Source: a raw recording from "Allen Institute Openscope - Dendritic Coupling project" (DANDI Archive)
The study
The project asks whether coupling between distal apical dendrites and cell bodies of cortical pyramidal neurons depends on how well visual input matches predictions. Awake, head-fixed mice, free to run on a wheel, were habituated to Gabor-patch sequences and natural movies whose patterns were violated in later sessions.

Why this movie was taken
One of many recordings, not chosen for its content; here natural movies play in their habitual forward direction. Female mouse 641331 (Rbp4-Cre;Camk2a-tTA;Ai93, 160 days), posteromedial visual area; GCaMP6f in layer 5 pyramidal neurons, brighter when calcium rises. Two simultaneous two-photon planes: left, nominal 20 µm, aimed at apical dendrites; right, nominal 376 µm, aimed at cell bodies. A bright cell can ghost at the same spot in the other panel. Clip 0 to 39.56 s, 135 frames: 'flower' 0.7-9.7, 10.7-19.7 and 20.7-29.7 s; 'Touch of Evil' 30.7-39.6 s; blank screen between. Mean running speed is 0-2 cm/s except about 28-32 s (16, then 13 cm/s). Motion-corrected; 2 raw frames (6.8 Hz) averaged per frame, spatial smoothing (stronger on right), 3-frame running mean, so fast events are blurred. Contrast is fixed but separate per panel. Scale not recorded; the view may be rotated or mirrored.

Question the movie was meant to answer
What calcium activity, if any, occurs in each plane during familiar movies, and how do its timing and location compare between planes and with the movies and running?

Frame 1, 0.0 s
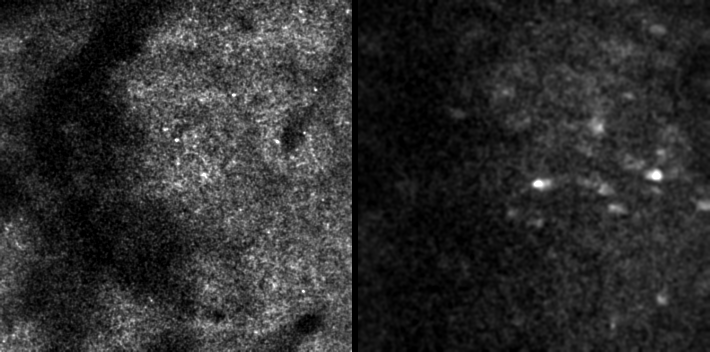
Layer 5 pyramidal neurons span most of the cortical depth. Their cell bodies sit deep and take mainly local and feedforward input, while each sends an apical dendrite up to branch as a tuft in layer 1, where feedback from other areas arrives. In other work, sodium spikes can travel back up this trunk and tuft input can trigger dendritic calcium spikes, so the two compartments may act together or apart. GCaMP6f reports the calcium that enters with either event. The experiment asks how far the two planes share activity while a habituated mouse watches familiar movies; here their timing can be compared, but a tuft cannot be traced to its own soma.

The mouse is nearly still and the first flower movie has not begun. In the superficial plane, the tufts form a fine, grainy mesh with scattered bright points, probably dendrites crossing the plane; the broad dark band and smaller dark gaps are probably blood vessels. In the deep plane, two compact, soma-sized spots stand out strongly and several neighbours glow weakly, while most of the population is dim. The deep tissue beneath the dark band is also dim, probably shadowed by the vessel, so silence there means little. One frame cannot separate ongoing firing from high resting fluorescence.

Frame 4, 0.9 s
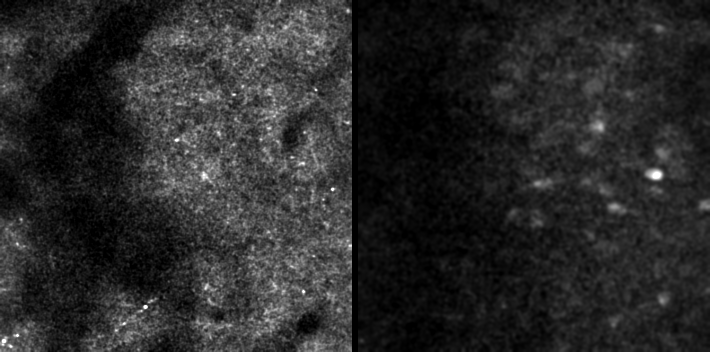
One layer 5 neuron is coming down from a burst of activity while, in the superficial plane, a separate thin process becomes active. In the deep plane, the soma nearer the vessel shadow fades to a faint remnant within about 0.9 s, the pace expected as calcium is cleared and GCaMP6f releases it after firing stops. Its glow at the start was therefore recent spiking. The other strong soma stays bright, so it either keeps firing or has high resting fluorescence.

Near the edge of the superficial plane, a straight row of bright beads appears faintly by 0.3 s and extends by 0.6 s, with more points in the adjacent corner. Calcium has probably risen along one tuft branch, though the beading could also mark an axon with boutons. No soma brightens strongly with it, but its parent cell may be out of view. The rise starts around or before movie onset, so the flower movie probably did not trigger it.

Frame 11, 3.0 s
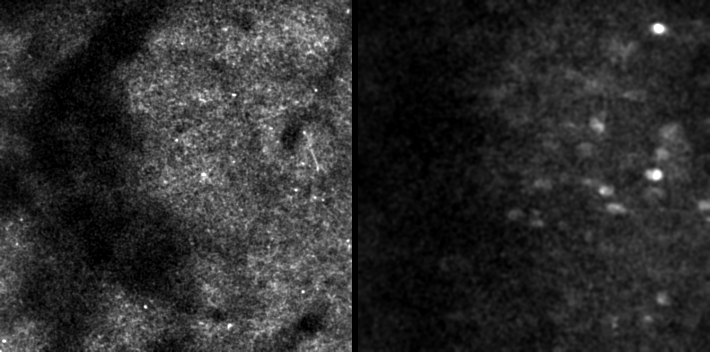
One layer 5 neuron now begins a strong burst about a second into the flower movie, while most of its neighbours barely change. In the deep plane, a soma near the edge is faint until 1.5 s, bright by 1.8 s and near its peak at 2.4 s. It is still bright at 3.0 s, so it is probably firing repeatedly. The delay is long for a response to movie onset; a later image feature or spontaneous firing fits better, and the repeats at 10.7 and 20.7 s can test this. The mouse is nearly still, so running is an unlikely cause.

In the superficial plane, the beaded process has mostly faded by 1.5 s. A different thin, straight process beside a small dark gap stands out along its length from 2.4 s, probably a tuft branch. Its rise follows the soma's and lies elsewhere in the field, so shared origin is unproven. By 3.0 s a second, weaker soma has also brightened.

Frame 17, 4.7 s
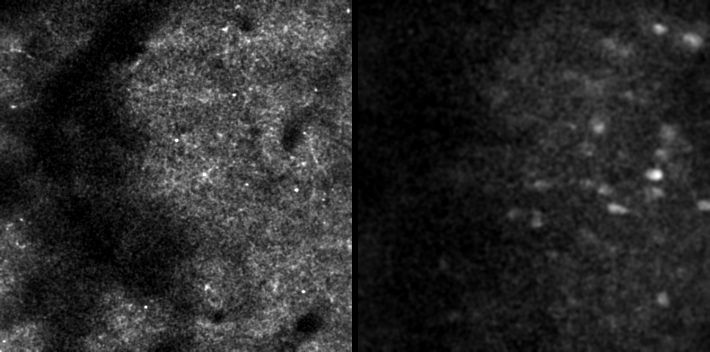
Layer 5 neurons become active in staggered, partly overlapping bursts rather than as one population, as expected if each cell responds to different movie content or fires spontaneously. In the deep plane, the bursting edge soma stays bright until about 3.8 s, then fades steeply, so its firing has probably slowed or stopped. The weaker soma that joined it also fades by 4.1 s. A broader, more diffuse soma brightens from 3.0 s, peaks near 3.5-3.8 s and declines. The soma just below the persistently bright one rises more modestly and peaks near 4.1 s, and another beside the edge soma appears at 4.1 s and is still bright at 4.7 s.

In the superficial plane, the straight process has largely faded by 3.5 s, when a short, thick segment and several spots toward and beyond the dark gap light up together; they peak near 3.8 s and are faint by 4.4 s. Their shared timing suggests branches of one tuft, or co-active tufts. The event overlaps the rises of both the diffuse soma and the soma below the bright one, so either could be the parent, and its shape and position argue against a soma ghost. By 4.7 s a different set of thin processes has appeared, mostly across the broad vessel.

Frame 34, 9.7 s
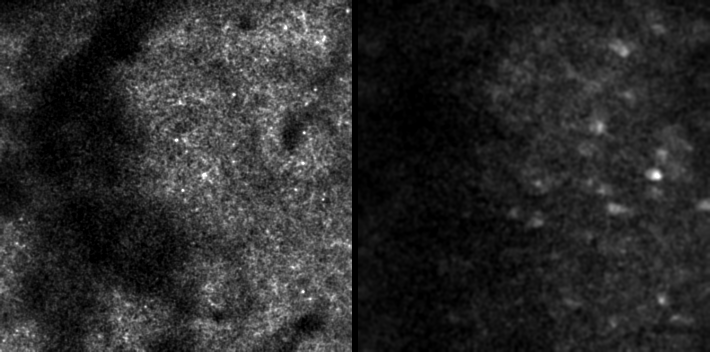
Between 4.7 and 9.7 s, superficial dendrites keep producing brief events, some with a soma rising alongside and some without. The thin processes across the broad vessel and a short segment at its near border stay active from 4.7 to 5.3 s, while a dim soma inside the vessel shadow brightens clearly and fades over nearly the same time. The processes lie well away from its ghost position, so this could be one cell's tuft and body, and it shows that the shadow weakens but does not hide activity.

The edge soma and its newly active neighbour dim by 5.6 s and are nearly lost by 6.5 s, as expected once spiking stops. Several thin processes around the small dark gap and well away from it then stand out at 6.5 s and have largely faded by 7.1 s, with no clear new somatic rise; their parents may be out of view, or some may be axons.

The diffuse soma has a second, smaller transient near 7.5 s. A soma close to the one bright at the start rises at 7.7-8.3 s, with a short superficial segment active at 7.4-8.0 s. An upper soma and points in one superficial corner brighten from 9.4 s, just before the movie ends. The strongest soma varies little, which favours high resting fluorescence over sustained firing. The mouse is nearly still, making running an unlikely trigger.

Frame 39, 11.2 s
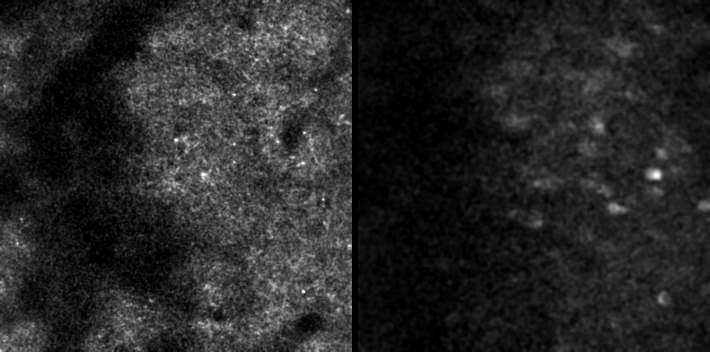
A brief pulse of activity ends as the flower movie gives way to the blank screen, and a different dendritic event follows in the blank. In the deep plane, the upper soma holds its calcium through 10.0 s, then dims clearly by 10.3-10.6 s, so its firing was probably short. The corner points in the superficial plane fade over nearly the same interval. They do not overlie that soma, so they are not its ghost; shared parentage or a common late-movie input is possible but unproven.

A short, straight process with a bright bead at one end, probably a tuft branch, stands out at 10.0 s, persists to 10.6 s and is faint by 10.9 s. It rises without movie drive, so it may reflect an offset response or spontaneous input.

A diffuse soma nearer the vessel shadow emerges around 10.6 s and remains raised at 11.2 s. Temporal averaging blurs whether it preceded the second flower onset at 10.7 s. The edge soma's repeat test is still to come.

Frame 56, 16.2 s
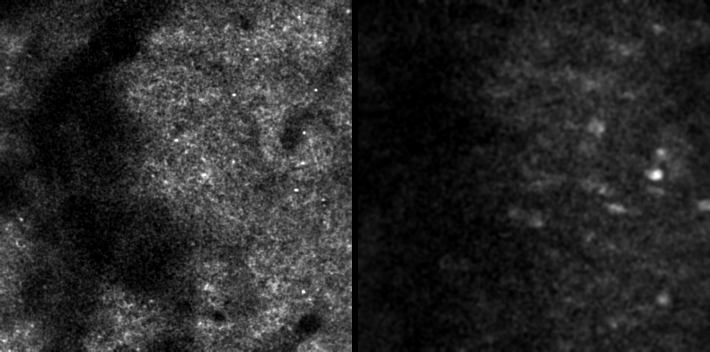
The familiar flower movie does not bring back the edge soma's burst, while the superficial plane keeps producing brief, local events. That cell was bright from 1.8 to about 3.8 s on the first pass, so a movie-locked response should span roughly 11.8-13.8 s. No comparable burst appears near it at 12.1, 13.0 or 13.6 s. This weakens the movie-feature explanation and favours spontaneous or unreliable firing, though one repeat cannot exclude a variable visual response. The diffuse soma near the vessel shadow has faded by 12.1 s, and the other somata change little.

In the superficial plane, a short, curved process beside the broad vessel is strongly active at 14.5 s, not at 13.6 s, and gone by 15.4 s. It is probably a tuft branch, and its shape and the lack of a matching bright soma argue against a ghost. A separate bright point, perhaps a dendrite seen end-on or a bouton, strengthens at 15.4 s and weakens by 16.2 s. The mouse is still nearly stationary, so running explains neither event.

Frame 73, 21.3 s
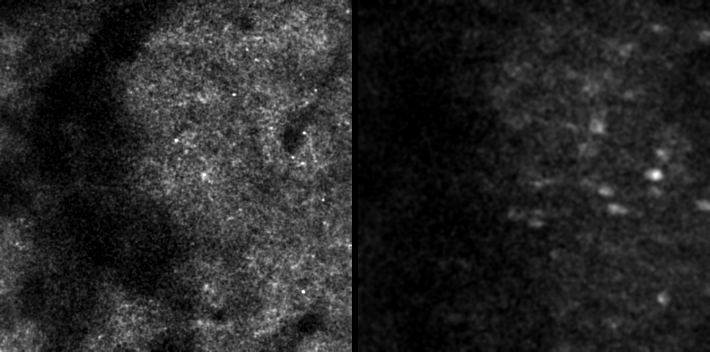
Three layer 5 neurons become active together as the second flower pass ends, and another bursts in the following blank. In the deep plane, a ring-shaped soma brightens modestly by 17.1 s, weakens, then rises more strongly at 19.5-20.1 s and is faint by 21.3 s, suggesting two bouts of spiking. Its ring fits GCaMP6f kept out of the nucleus. The diffuse soma that was active near 3.5 and 7.5 s is active again at 18.0 s and mostly faded by 18.9 s.

An upper soma and a dimmer soma lower in the field rise with the ring soma from 19.5 s. This upper soma is not the cell that rose late in the first pass, which now stays flat, so the late-movie response has not repeated. The compact soma is very bright at 20.1-20.7 s and dim by 21.3 s; it is the same cell that rose more weakly at 3.0-3.5 s. Movie offset or spontaneous input could have driven it.

In the superficial plane, a branched process beside the small dark gap and a short one farther away are active together at 19.2-19.8 s and mostly fade by 20.4 s. They overlap all three co-active somata, so their parent is ambiguous. Only faint curved processes beside the gap accompany the compact soma's burst.

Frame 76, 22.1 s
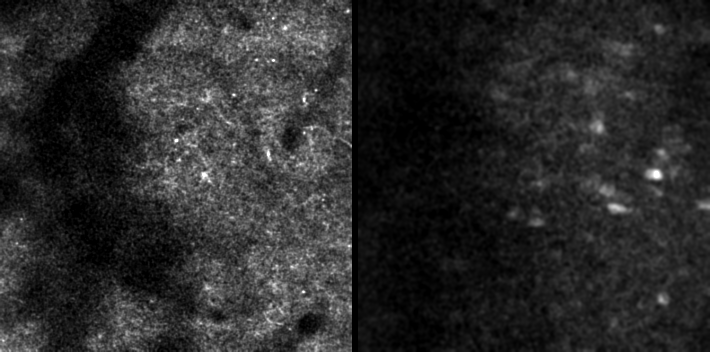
Several superficial dendrites become active together about a second into the third flower pass, while layer 5 somata change only modestly. A short, thick segment beside the small dark gap is faint at 21.6 s and strong by 21.8 s, along with a spot on the gap's far side. Thin, curved processes around and beyond the gap also stand out, and all persist at 22.1 s. Calcium has probably risen in branches of one or more tufts, though some thin processes could be axons. The shared timing suggests back-propagating spikes from a common cell or shared layer 1 input.

In the deep plane, one elongated soma begins to strengthen by 22.1 s, a possible but untraceable partner. The edge soma's burst would be expected from about 21.8 s, and no comparable rise appears yet, although its window is still open. The thick segment lies apart from the one active at 3.5 s, and that earlier set stays silent now, so this is a different group of branches and the movie has not brought the first one back.

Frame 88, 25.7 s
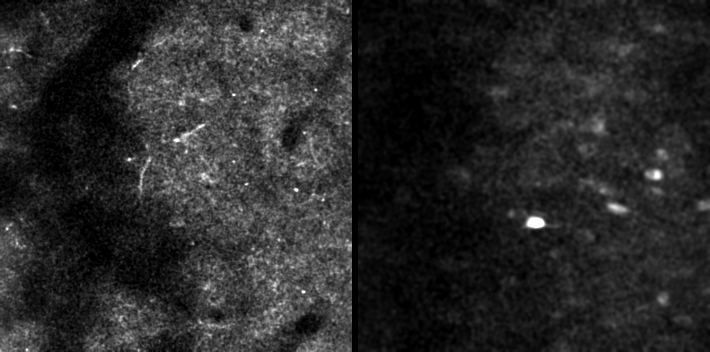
Two layer 5 neurons burst in succession during the third flower pass, each with superficial processes active around its onset. The elongated soma climbs steeply from 22.1 s, is near the top of the display range by 22.4 s, and declines from about 24 s, still somewhat raised at 25.7 s. The dendrites seen at 21.8-22.1 s remain active at 22.4 s and fade by 22.7 s, so they slightly lead and overlap its onset; one cell remains possible, though they do not last through its long burst. Faint superficial patches directly above this soma, and above the second at 25.7 s, are probably ghosts.

The second soma, nearer the vessel shadow, brightens at 25.1 s and much more strongly by 25.4-25.7 s. Over the same interval, straight and curved processes strengthen beside the broad vessel, away from its ghost position, consistent with back-propagating spikes in its tuft or shared input to several.

The processes on the vessel's far side, with a segment at its near border, are a separate case. The same set was active at 4.7-5.3 s, when this soma was silent. The dim soma inside the vessel shadow rises with them both times, so it is the better candidate parent. They recur 4.0 and 4.4 s into the first and third flower passes but did not appear at that point in the second. The edge soma again shows no comparable burst, further weakening movie locking for that cell.

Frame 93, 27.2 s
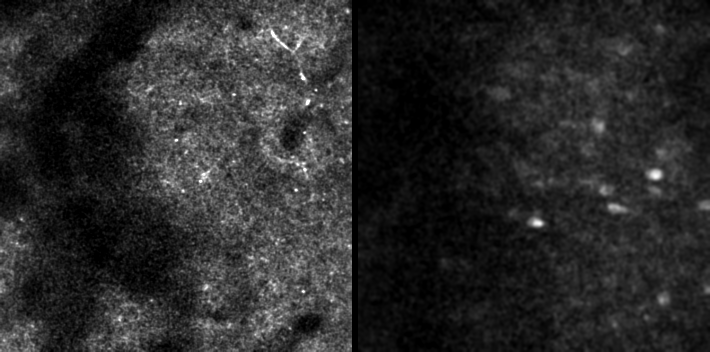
The layer 5 burst near the vessel shadow winds down, and a new set of superficial processes becomes active while a few other somata rise modestly. The bursting soma stays very bright through 26.3 s, then dims steadily to 27.2 s, whereas the processes beside the broad vessel are already faint by 26.0 s and nearly gone by 26.3 s. If they are branches of the same cell, faster calcium clearance from thin dendrites could explain the gap, but the mismatch equally allows separate sources.

In the superficial plane, a small branching cluster strengthens by 26.6 s. A curved, beaded process along the small dark gap also emerges then, and could be a dendrite or an axon with boutons. A forked process, faint at 26.9 s, is strong at 27.2 s; bright segments between it and the gap rise with it, probably parts of one tuft weaving through the plane.

In the deep plane, the compact soma has a modest transient peaking at 26.6 s and the dimmer soma lower in the field peaks at 26.9 s, both near the beaded process in time. A soma cut by the field edge rises by 27.2 s with the forked process. These are possible partners rather than proven ones, and a parent outside the view is equally possible. The events begin before the running bout at about 28 s, though pre-running arousal cannot be excluded.

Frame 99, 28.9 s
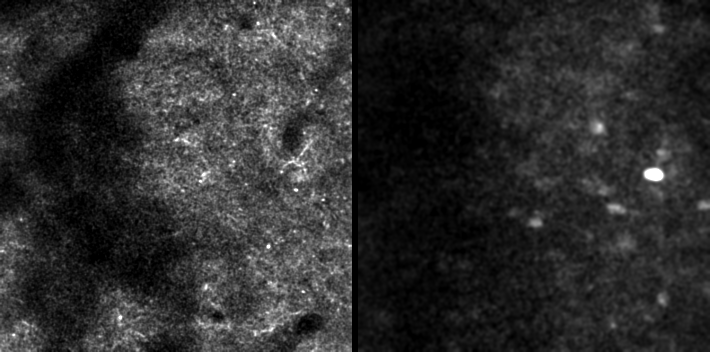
The layer 5 neuron that has glowed steadily throughout now fires a strong burst, at about the time the mouse starts to run and late in the third flower pass. Its soma strengthens at 28.3 s and is intensely bright by 28.6-28.9 s, so it probably combines high resting fluorescence with real spiking. A few others rise more modestly, notably the dimmer soma lower in the field, one at the upper edge, and one between the vessel shadow and the strongest cell, while most stay flat. The onset of running therefore accompanies activity in a small subset. Arousal could have driven them, but a single coincidence cannot show that.

In the superficial plane, the forked process has faded by 28.0 s. By 28.6 s, the branched process beside the small dark gap is active, with others at a distant dark gap and in mid-field. It is the same branch set that was active at 19.2-19.8 s, when the mouse was still and the strongest soma did not burst. The lower soma rises with it on both occasions, making that cell a better candidate parent than the strongest soma. The diffuse patch above the strongest soma is probably its ghost.

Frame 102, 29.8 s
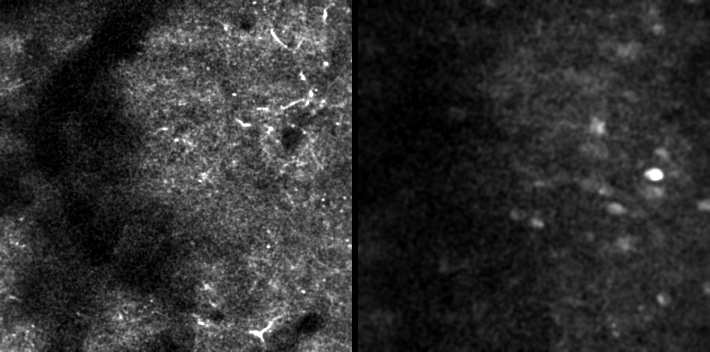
Many superficial dendrites become active during the running bout as the third flower pass ends, and several layer 5 somata rise with them. At 29.2-29.8 s, a curved process, a chain of thick spots and a straight branch appear beyond the small dark gap, with a sharp fork at the distant gap, while the branched process beside the near gap peaks at 29.2 s and fades. In the deep plane, the strongest soma stays very bright, the lower soma peaks at 29.2 s with that branched process, and the soma just below the strongest one peaks at 29.5-29.8 s.

Much of this is a return of branches seen earlier. The curved, forked process was active at 27.2 s, and the thick segment and spots by the gap at 3.5-4.1 s. The soma below the strongest one also rose at 3.8-4.1 s, so it may be their parent; the diffuse soma, the other candidate then, is silent now.

Several tufts therefore seem to be co-active, through back-propagating spikes, arousal-related layer 1 input or both. The dark gap looks more compact, but active branches cross its upper end and it looked the same at 3.5-3.8 s with the mouse still. Fixed bright points stay in place, so calcium explains this better than an axial shift, although a small one cannot be excluded.

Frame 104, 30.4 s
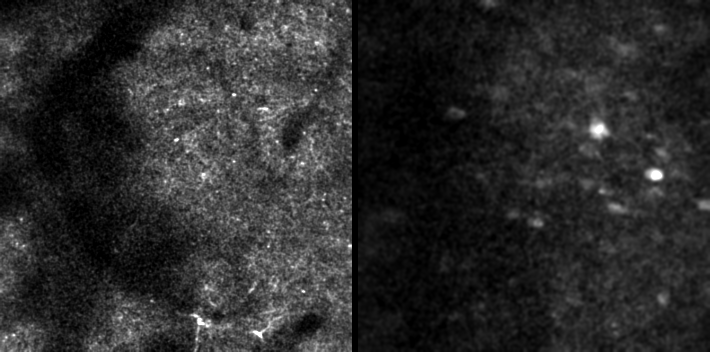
One layer 5 neuron begins a burst in the blank after the third flower pass, while most of the dendrites active during the movie's last second fall silent. In the deep plane, a soma between the vessel shadow and the strongest cell, which rose weakly at 28.6 s, is modest at 29.8 s, brighter at 30.1 s and very bright by 30.4 s. A dim soma inside the vessel shadow rises with it. Movie offset, ongoing running or spontaneous input could drive them. The strongest soma stays bright, while the lower soma and the one just below the strongest cell dim.

In the superficial plane, the curved process, chain of spots and straight branch weaken at 30.1 s and are nearly gone by 30.4 s, about as their candidate somata decline, so calcium clearance is the simplest explanation; with the crossing branches dark, the small gap looks elongated again. Near the distant gap, a branched process with a thin extension strengthens from 30.1 s while the adjacent fork dims. It rises with both newly active somata, so back-propagating spikes are possible, but the parent is ambiguous.

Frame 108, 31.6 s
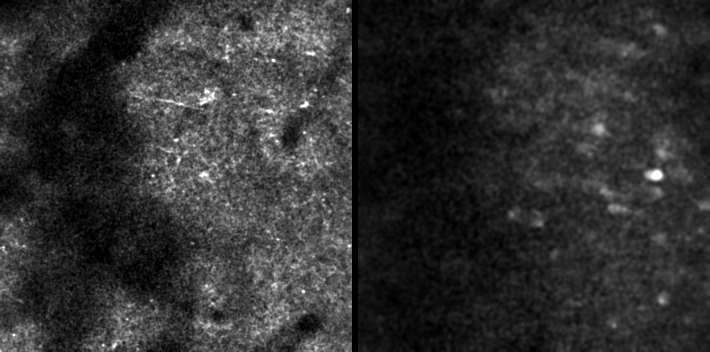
The tufts begin a scattered activation soon after "Touch of Evil" starts at 30.7 s, while no layer 5 soma in view shows a burst to match. In the superficial plane, a straight process beside the broad vessel and a thick, tangled cluster at its end emerge at 31.3 s and are strong by 31.6 s. A short beaded process, spots beside the small dark gap and fine branches lower in the field rise with them. Fixed bright points keep their places and brightness, so calcium explains this better than a focus shift. Movie onset, continuing running or shared arousal input could drive it.

In the deep plane, the soma that burst at 30.4 s holds at 30.7 s, then dims steeply, so its firing was brief. The branched process near the distant gap fades slightly earlier, nearly gone by 31.0 s, which fits faster clearance from thin dendrites but does not prove a shared cell. The strongest soma stays bright. The diffuse background of both planes rises from 30.7 s, probably neuropil recruited by the movie or by running, although shared optical changes cannot be excluded.

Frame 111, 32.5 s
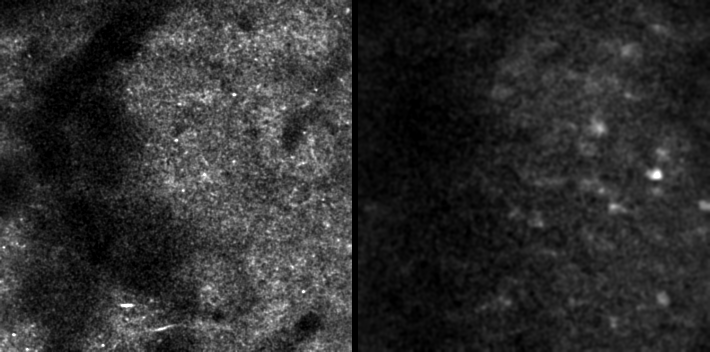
The scattered tuft activation after "Touch of Evil" onset ends, and activity passes to a different pair of superficial processes with a dim deep soma rising alongside. The straight process and its tangled cluster hold through 31.9 s, fade by 32.2 s and are nearly gone at 32.5 s; the thick spot beside the small dark gap dims with them. Fixed bright points persist, so calcium clearance probably explains most of this. The diffuse background of both planes peaks at 31.9 s, its highest in the clip so far, and falls as running ends at about 32 s.

Across the broad vessel, a short, thick segment and a longer thin process appear together at 31.9 s and strengthen by 32.2-32.5 s, consistent with branches of one tuft or co-active tufts. A faint soma-sized patch in the deep plane rises over the same frames. It lies between and clearly apart from the two processes, too far off for a ghost, so it may be a dim soma coupled to them, although one event cannot prove it. A soma at the field edge brightens modestly at 31.9-32.2 s and is already weakening at 32.5 s. The strongest soma remains bright but is dimming.

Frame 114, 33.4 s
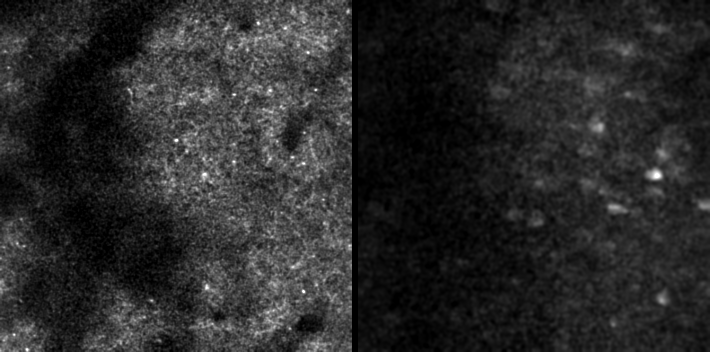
The paired superficial activation ends as the mouse returns to rest, and the layer 5 somata keep a nearly steady pattern as "Touch of Evil" continues. The short, thick segment and the longer thin process are still clear at 32.8 s but nearly gone together by 33.1 s. Because each frame is averaged over time, so sudden an end implies a brief calcium rise, probably under a second, in branches of one tuft or co-active tufts. A focus shift as running stopped could also end it, but the small dark gap and most bright points stay in place, so calcium is favoured.

In the deep plane, the faint patch offset from the segment fades with a short lag, still visible at 33.1 s and back to baseline by about 33.4 s. A slower decline than in the processes is unlike a ghost and fits a dim soma clearing calcium more slowly than thin branches. The strongest soma stays bright, while the other somata hardly change. A short curved process at the broad vessel's border and one bright point lower in the field emerge weakly from 33.1 s, with no matching somatic burst.

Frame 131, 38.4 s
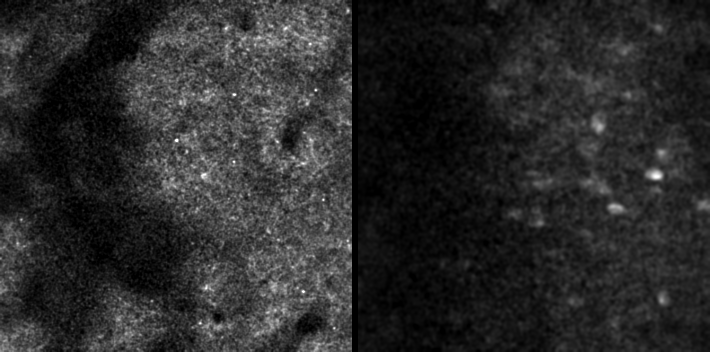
The superficial plane settles into small, local events while the layer 5 somata stay close to baseline, although "Touch of Evil" is still playing and the mouse is at rest. The short curved process at the broad vessel's border is gone by 34.2 s. A thin, straight process beside the small dark gap, just visible at 33.4 s, is clear at 34.2-35.1 s and mostly faded by 36.0 s. It is probably a tuft branch, though an axon is possible. The gap stays elongated and nearby fixed points persist, so calcium explains it better than a focus shift. No soma bursts with it. A close pair of spots near the upper field edge then brightens briefly at 36.0 s, perhaps dendrites seen end-on or boutons.

In the deep plane, a soma cut by the upper edge rises modestly at 36.6 s and fades by 38.4 s, without an obvious dendritic partner. The strongest soma stays nearly constant, consistent with its high resting fluorescence. Continuing movie input and rest thus coexist with sparse, loosely matched activity in the two planes.

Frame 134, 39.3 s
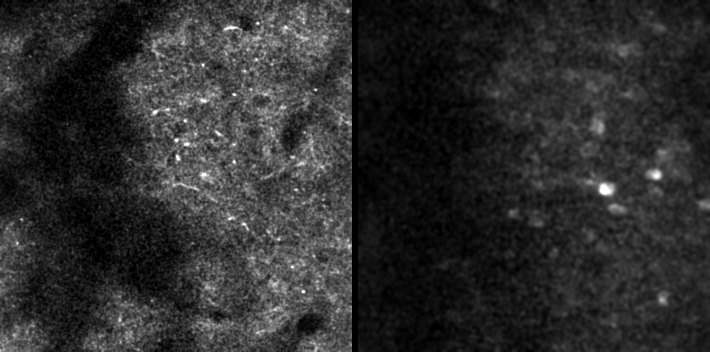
One layer 5 neuron bursts abruptly just before "Touch of Evil" ends, and many superficial processes appear with it, one of the closest matches in timing between the planes. In the deep plane, the compact soma near the elongated cell rises only slightly by 39.0 s but is the brightest in view by 39.3 s. It is the same cell that burst in the blank at 20.1-20.7 s and rose weakly near 3 and 26.6 s. Its neighbours hold or dim slightly, so real spiking fits better than a focus change.

In the superficial plane, a curved process at the upper dark gap, short segments near the broad vessel and thin branches across mid-field all emerge at 39.3 s, mostly away from the soma's ghost position. Back-propagating spikes could have entered this cell's tuft, or shared layer 1 input could have driven several tufts. The same branches stayed almost dark during this soma's strong burst at 20.4 s, which weakens a simple pairing. However, the present burst is larger, and in mouse V1 about 40% of somatic events fade before reaching the tuft (PMC6974354), so a shared cell remains possible.

The fixed bright points persist and the dark patches were already present earlier, so axial drift is not needed. With a single pass of this movie, movie locking cannot be tested.

